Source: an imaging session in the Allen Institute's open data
# Two seconds of standing still: the visual cortex of a mouse that ran two kilometres

Most accounts of the mouse visual cortex treat rest as the baseline and ask what running adds. This mouse reversed the question. She covered about two kilometres in 76 minutes, moving for 85% of the time at a median 56 cm/s. Every 20 to 30 seconds she stopped, typically for 1.9 seconds, and then set off again. Her 156 brief stops show how quickly the cortex can leave its running state and return to it.

Two seconds were enough. The typical neuron lost about a third of its response to the film she was watching, and what remained formed a partly different pattern, faintly displaced across the cortex as though her gaze had moved. A small group of neurons became more active instead. They were concentrated in a thin band about 200 µm below the surface, just above an abrupt change in how selective the cells were.

## The circuit and the experiment

The primary visual cortex receives signals from the eye by way of the thalamus, chiefly in layer 4. Layer 4 drives layer 2/3 above it, which also receives feedback from other cortical areas and is regulated by several kinds of inhibitory interneuron. Neighbouring cells look at neighbouring parts of the scene, so the cortex holds a map of the retina. Running is known to strengthen visual responses in this circuit.

The mouse was a seven-month-old female from the Allen Institute's open data. Her neurons, excitatory and inhibitory alike, made the calcium indicator jGCaMP8s, which brightens when a cell fires. It was tethered to ribosomes to keep it in the cell bodies. A two-photon microscope followed 3,954 neurons about nine times a second, at eight depths from 51 to 333 µm under one patch of cortex 400 µm wide. "Activity" below means firing inferred from this fluorescence, with each cell scaled to its own average.

She was head-fixed on a disc and had no task. She saw 28 sequences of film clips once each, then one 81-second film 20 times, then 27 more sequences once each. The repeated film allows the same pictures to be compared between running and standing. Neither the pictures nor measurements of her eyes were available for this account, and cell types and layers are inferred. All measurements come from this one session.

## Nearly every neuron follows the film

The population doubled its activity about 0.15 seconds after a new sequence began. All but two of the detected neurons repeated their response to the film more closely than chance allows, with a median correlation of 0.35 between single showings. Discounting the glow of the surrounding tissue barely changed this reliability. While the mouse ran, 100 randomly chosen cells were enough to identify which of the film's 162 half-seconds was on the screen 86% of the time.

Most cells spoke rarely. The median neuron produced about four large calcium transients a minute, each roughly doubling its brightness for 0.6 seconds. About 5% of cells were in such a transient at any instant of running. Their departures from their usual responses were almost independent, with a mean correlation between pairs of 0.006. The likely explanation is the standard one: each cell waits for particular features in its own part of the scene, and sustained running holds the shared fluctuations of arousal low.

## A brief stop costs as much as a long pause

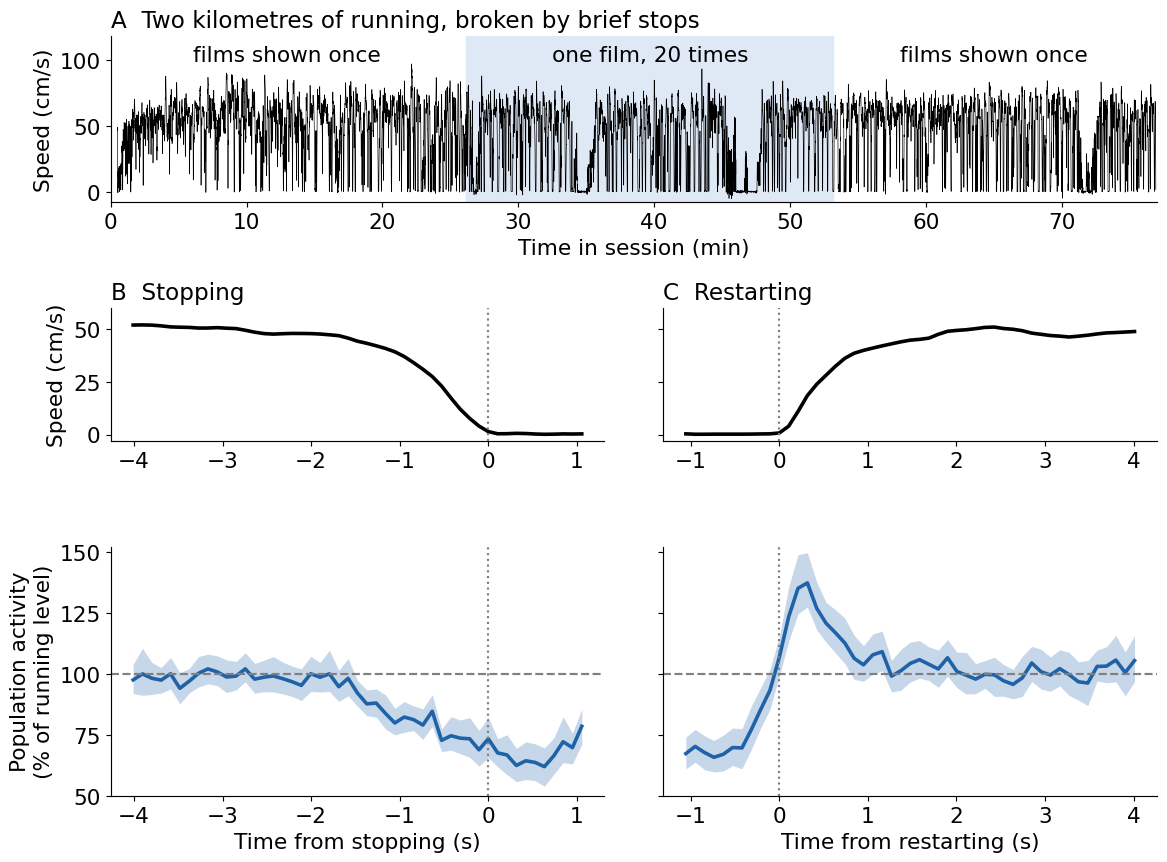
*Running speed through the session (A), and activity around the 64 brief stops in the repeated film (B, C). The 100% line is activity at the same moments of film on showings when the mouse ran. Shading gives 95% intervals.*

During brief stops the population fell to 72% of its running level for the same pictures (95% interval 69–75%). It fell in 60 of the 64 stops. Three pauses of about 40 seconds each, from two episodes, brought it to 75%, so standing for longer removed nothing more. The disc jittered during those pauses, however, and she may have been grooming rather than resting.

The decline began about 1.5 seconds before the disc halted, as she slowed, and reached 62% just over half a second after the halt. Recovery was more abrupt. Activity was already back at its running level as the disc began to turn. It overshot to 137% at 0.3 seconds and settled within about a second. Once she was running, speed hardly mattered: activity differed by only 5% between 30–50 cm/s and speeds above 65 cm/s.

The loss fell on each cell's best moments. Strong responses shrank to less than half, while activity at moments when a cell was normally almost silent rose by about three quarters. Across the session, 59% of neurons were significantly less active when she stood still and 7% were more active.

Other work offers a signal with this switch-like character. Acetylcholine-releasing axons in visual cortex report whether a mouse is moving better than how fast (Yogesh and Keller, 2024, eLife). In that study, though, layer 2/3 responded to the start of running before those axons did, and stimulating them mainly affected layer 5. The speed of the change here points to a fast input tied to movement, perhaps from motor cortex or thalamus, more than to a slow ebb of arousal. That remains a guess, since arousal was not measured.

## Stopping alters the pattern and skews it across the cortex

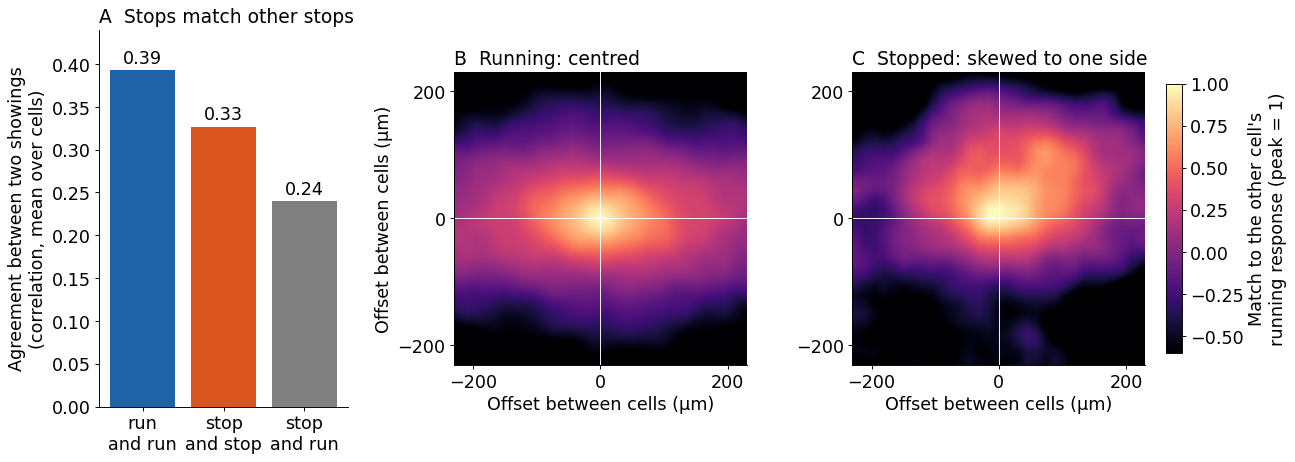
*A: how well a cell's response repeats at the same moments of film. B, C: how well it matches the running response of other cells, according to where those cells lie relative to it along the cortical surface. Each map is scaled to its own faint peak, a correlation of order 0.01.*

If stopping only turned each cell down and left it noisier, two stopped showings would agree with each other less than either agreed with a running showing. The opposite happened. At matched moments of film, a cell's responses correlated at 0.39 between two runs, 0.33 between two brief stops, and only 0.24 between a stop and a run. Allowing for noise, the stopped and running patterns correlated at about 0.7, so stopping kept much of the pattern and repeatably changed the rest. Read by the running pattern, 100 cells identified the moment 41% of the time during stops, against 77% at the same moments during running. The long pauses were less repeatable, agreeing with one another no better than with running.

Part of the difference had a direction. During running, a cell most resembled the cells directly above and below it, and the resemblance faded with distance, as expected from a map of the retina. During stops, cells also took on a trace of the running responses of cells roughly 100–150 µm away on one particular side. The best match stayed in place, but the centre of the matching region moved by about 35 µm. The skew pointed the same way in 55 of the 64 stops, each judged against a direction found from other showings. It also appeared in the long pauses and during slow walking, and on a few showings, notably the first, it was as clear during fast running.

The simplest explanation is that her eyes took up a different position for part of the time she stood still, sliding the picture across the retina and so across the cortex. Movement of the brain under the microscope is a poor explanation, because a slip of that size would span many cell bodies. Eye movements could also contribute to the burst at each restart, since saccades drive this cortex both through the retina and through the pulvinar nucleus of the thalamus (Miura and Scanziani, 2022, Nature).

Without eye measurements this is an inference, but it matters for the previous finding. A shift of gaze would by itself weaken cells' best responses and fill in their silent moments. Some of what looks like a change in cortical gain may be a change in what the eye was seeing.

## A thin band of neurons prefers stillness

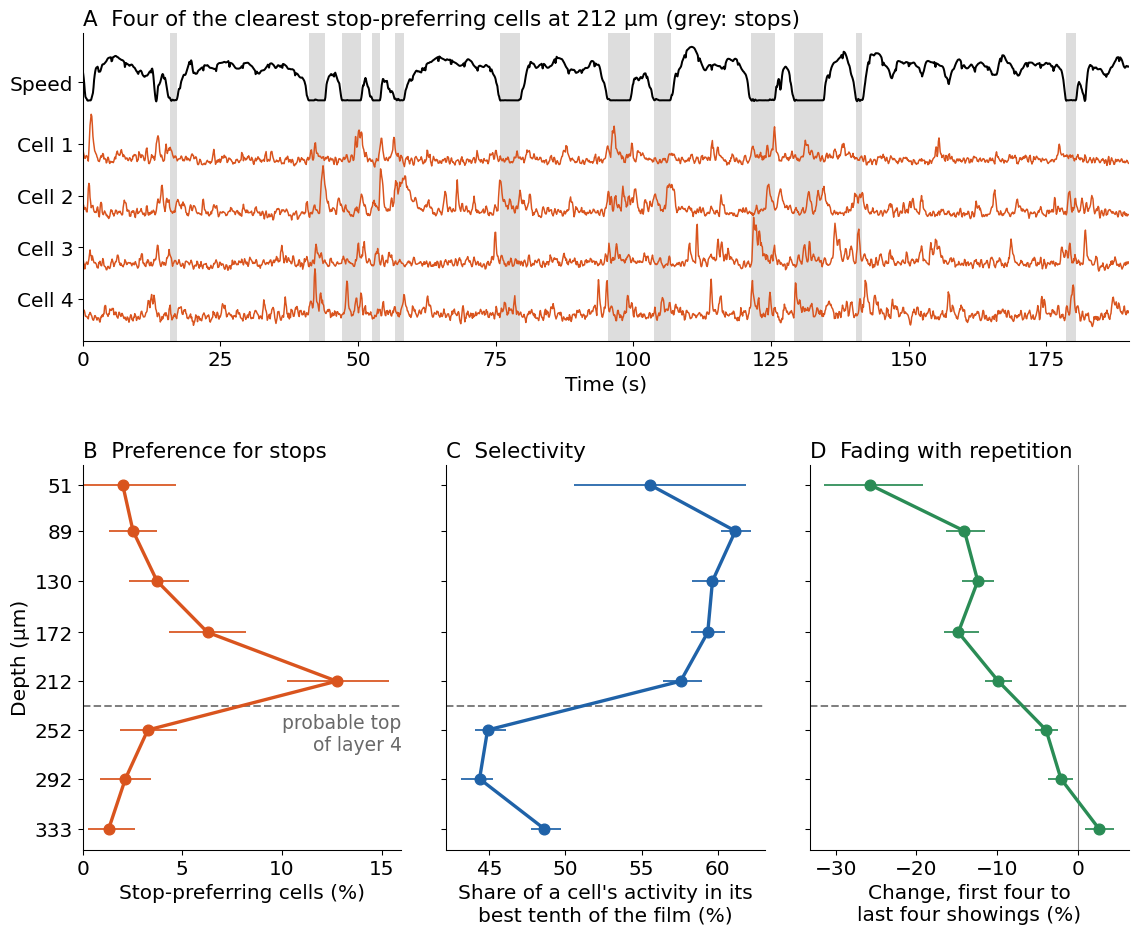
*A: four stop-preferring cells. B–D: three properties by depth, with 95% intervals across cells. The dashed line marks the step in selectivity.*

A cell's reaction to stopping was a stable trait. Its size and sign in the repeated film predicted those in the other films, with a correlation of 0.77 across cells. This argues against gaze as the whole explanation, since the pictures were different. In all, 188 neurons (4.8%) were at least one and a half times as active during stillness in both sets of films, where chance overlap would give about 25. They typically doubled their activity, stayed elevated through the long pauses, and peaked as the mouse set off again. They were visual cells too, following the film as reliably as the rest.

Their depth was the surprise. They made up 2–4% of neurons in the top three planes, 6% at 172 µm and 13% at 212 µm. Only 40 µm deeper the share was back to 3%, and it fell to 1% in the deepest plane. At 212 µm they were scattered among ordinary running-enhanced cells. The peak at that depth appeared separately in the once-shown films, the brief stops and the long pauses.

A cell that slips into focus whenever the animal stops would mimic this behaviour, but its resting brightness should then rise too. In these cells the resting level rose by only 1%, while the brightest moments rose by 11%. They brightened even as the tissue around them dimmed, and the band remained among the cells with the cleanest signals.

One guess is that the bottom of layer 2/3 holds a distinct kind of excitatory cell that receives more inhibition than excitation during running, and is released when the animal stops. Such a cell would signal visual input that the animal's own movement does not account for. The film here was never coupled to her running, so that idea was not tested. The peak also rests mainly on one imaging plane, and needs confirming in another mouse.

## Just below the band, selectivity drops in one step

From 89 to 212 µm, the median neuron packed 58–61% of its activity into its best tenth of the film, with the best moments chosen on separate showings. At 252 µm the share fell to 45%, and it stayed at 44–49% below. Almost the whole change took place between two planes 40 µm apart, and it persisted among cells of equal signal quality. A second change came one plane deeper. Activity in the film's busiest passages was four to five times that in the quietest from 89 to 252 µm, but only about twice at 292 and 333 µm, where cells kept going through the lulls.

The step in selectivity may mark the top of layer 4, which would put the stop-preferring band at the base of layer 2/3. Cell bodies were narrowly smallest at 252 µm, as expected of layer 4, although that is shallower than the layer is usually placed. The large cells at 333 µm may already belong to layer 5. In anaesthetised mice, cells also become more responsive and slightly less selective for orientation towards layer 4, though gradually (O'Herron and colleagues, 2020, eNeuro).

The probable mechanism is that layer 4 cells, driven directly by the thalamus, answer a wider range of pictures, whereas layer 2/3 cells, under strong inhibition, fire only when several inputs coincide. One caution is that calcium signals decayed somewhat more slowly in the deep cells, which could exaggerate the step.

## The upper layers tire of the film

Between the first four and the last four showings, counting only fast running, activity fell by 26% at 51 µm and by 10–15% from 89 to 212 µm. In the three deepest planes it changed by 4% or less. At 51 µm, 19% of cells lost more than half their response, while no cell below the step did. When new films resumed, activity rebounded by 29% at 51 µm and by about 10% from 89 to 172 µm, though not at 212 µm.

The rebound argues against bleaching of the indicator, and the focus drifted by less than 1 µm. Because the presumed input layer held steady, the fading probably arises within the upper cortex, through weakening synapses, growing inhibition or the withdrawal of feedback that favours novelty. Familiarity is not the only candidate. The top four planes also responded 10–13% less to the late once-shown films than to the early ones, so time in the session contributes. The new films may also simply have been stronger stimuli.

## Two small groups track how busy the circuit is

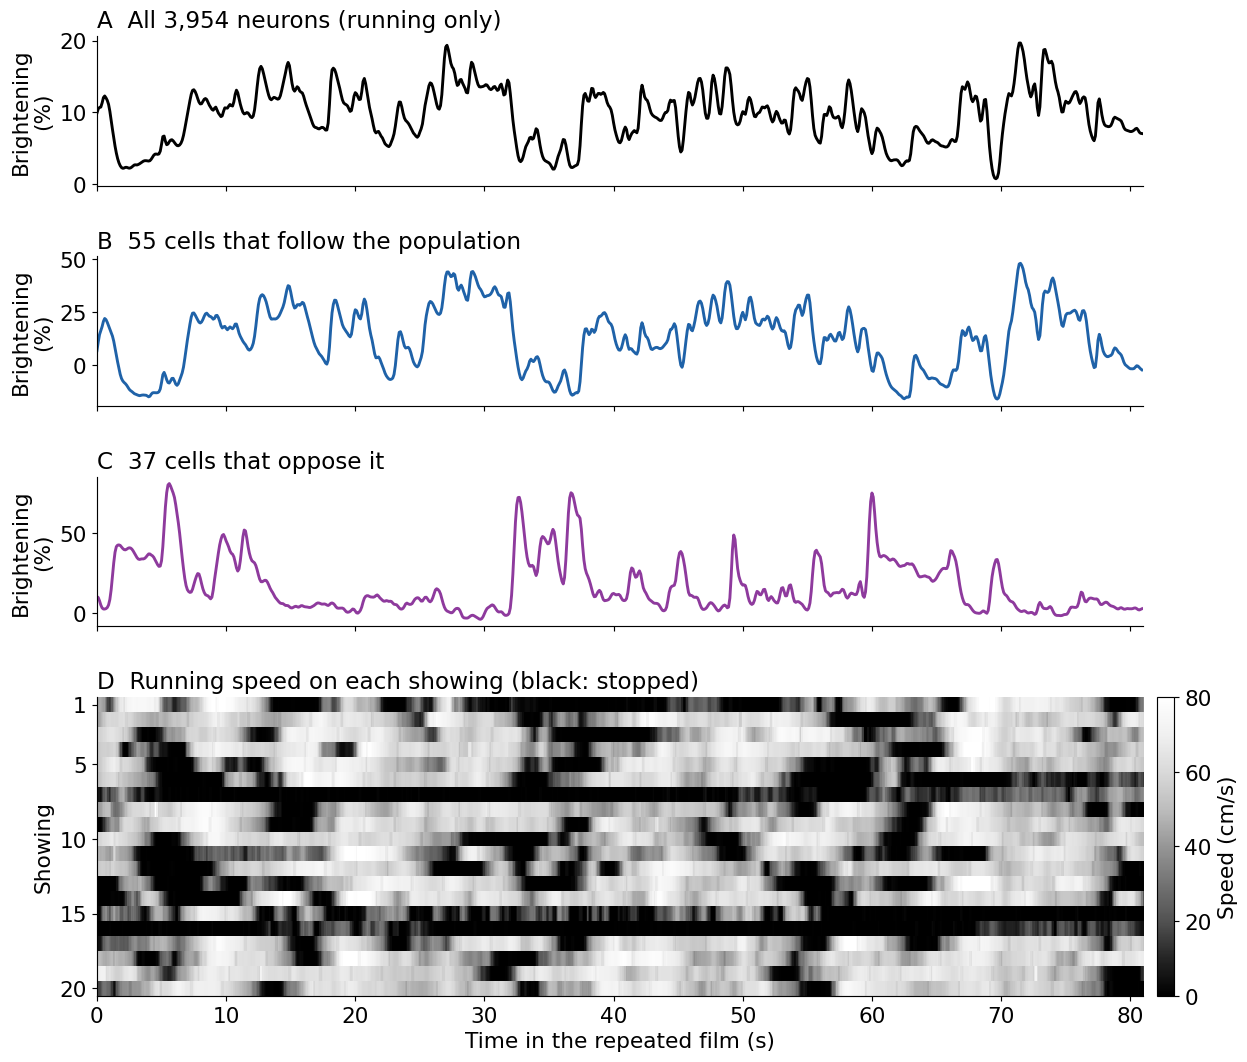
*A–C: average responses to the repeated film during running. The two small groups were picked using the other films. D: the mouse's speed on each showing.*

Fifty-five neurons (1.4%) behaved like meters of the whole population. Their average response to the repeated film correlated at 0.93 with that of all the other cells, against 0.81 for 55 random cells. Singly they reached a median 0.72, against 0.23 for other neurons. Most fluctuated continuously instead of producing rare transients. They were also unusually sensitive to stopping: every one dimmed, by a median 11% of its raw brightness against 2% for the typical neuron.

Thirty-seven neurons (0.9%) did the reverse, with a correlation of −0.65. They were six times as active in the film's quietest passages as in its busiest, whereas the population was 3.6 times as active in the busiest. They were distinct from the stop-preferring group. They needed both a lull and movement for their full response, and stopping during a lull cut their activity by 45%. Both groups are the extremes of a continuous range.

The session held only about 15 seconds without a film, at its beginning and end. In those two stretches the opposing cells ran at 2.2 and 2.9 times their session average, while the population fell to 0.9 and 0.5 times its own. Across all neurons, activity before the first film modestly resembled activity in the film's lulls (correlation 0.28) and not in its busy passages (−0.10). On this slender evidence, a lull returns the circuit part of the way to its unstimulated state.

The followers resemble parvalbumin or somatostatin interneurons, which pool the activity of many neighbours and become more active with running during visual stimulation (Pakan and colleagues, 2016, eLife). The opposers resemble VIP interneurons, which are active during running, favour weak stimuli and are suppressed by strong ones (Millman and colleagues, 2020, eLife). Mutual inhibition between somatostatin and VIP cells would produce such a seesaw. These identities are guesses, and a third of the opposers lay in the two deepest planes, where VIP cells are usually scarcer.

## The film nudges the mouse's pace

Nothing rewarded her for watching, yet her running was partly locked to the film. Her speed profiles on different showings correlated at 0.12, which is small but exceeded all of 5,000 time-shifted comparisons. Averaged over the 16 showings without long pauses, her speed ranged from 21 to 67 cm/s depending on the moment of film, where chance would give about 30 to 58.

She tended to slow in passages that drove the cortex weakly. The population's film response, measured only while she ran, correlated best with her average speed one second later, at 0.49. The once-shown films gave the same delay, with a correlation of about 0.2. In those films, her chance of stopping within three seconds of steady running was 13% when the cortex had been quietest and 5% when it had been busiest. Some of this may reflect her own state, since fluctuations unrelated to the pictures also preceded changes in speed. In the repeated film the trend in stopping was too weak to distinguish from chance, and the places where she stopped drifted over the showings.

Vigorous passages may arouse her or urge her on, through this cortex or through parallel visual pathways in the midbrain. The recording cannot tell which. It does show that seeing and running are entangled in this animal: the film biases when she runs, and within about a second of each stop or restart the cortex represents the film differently.

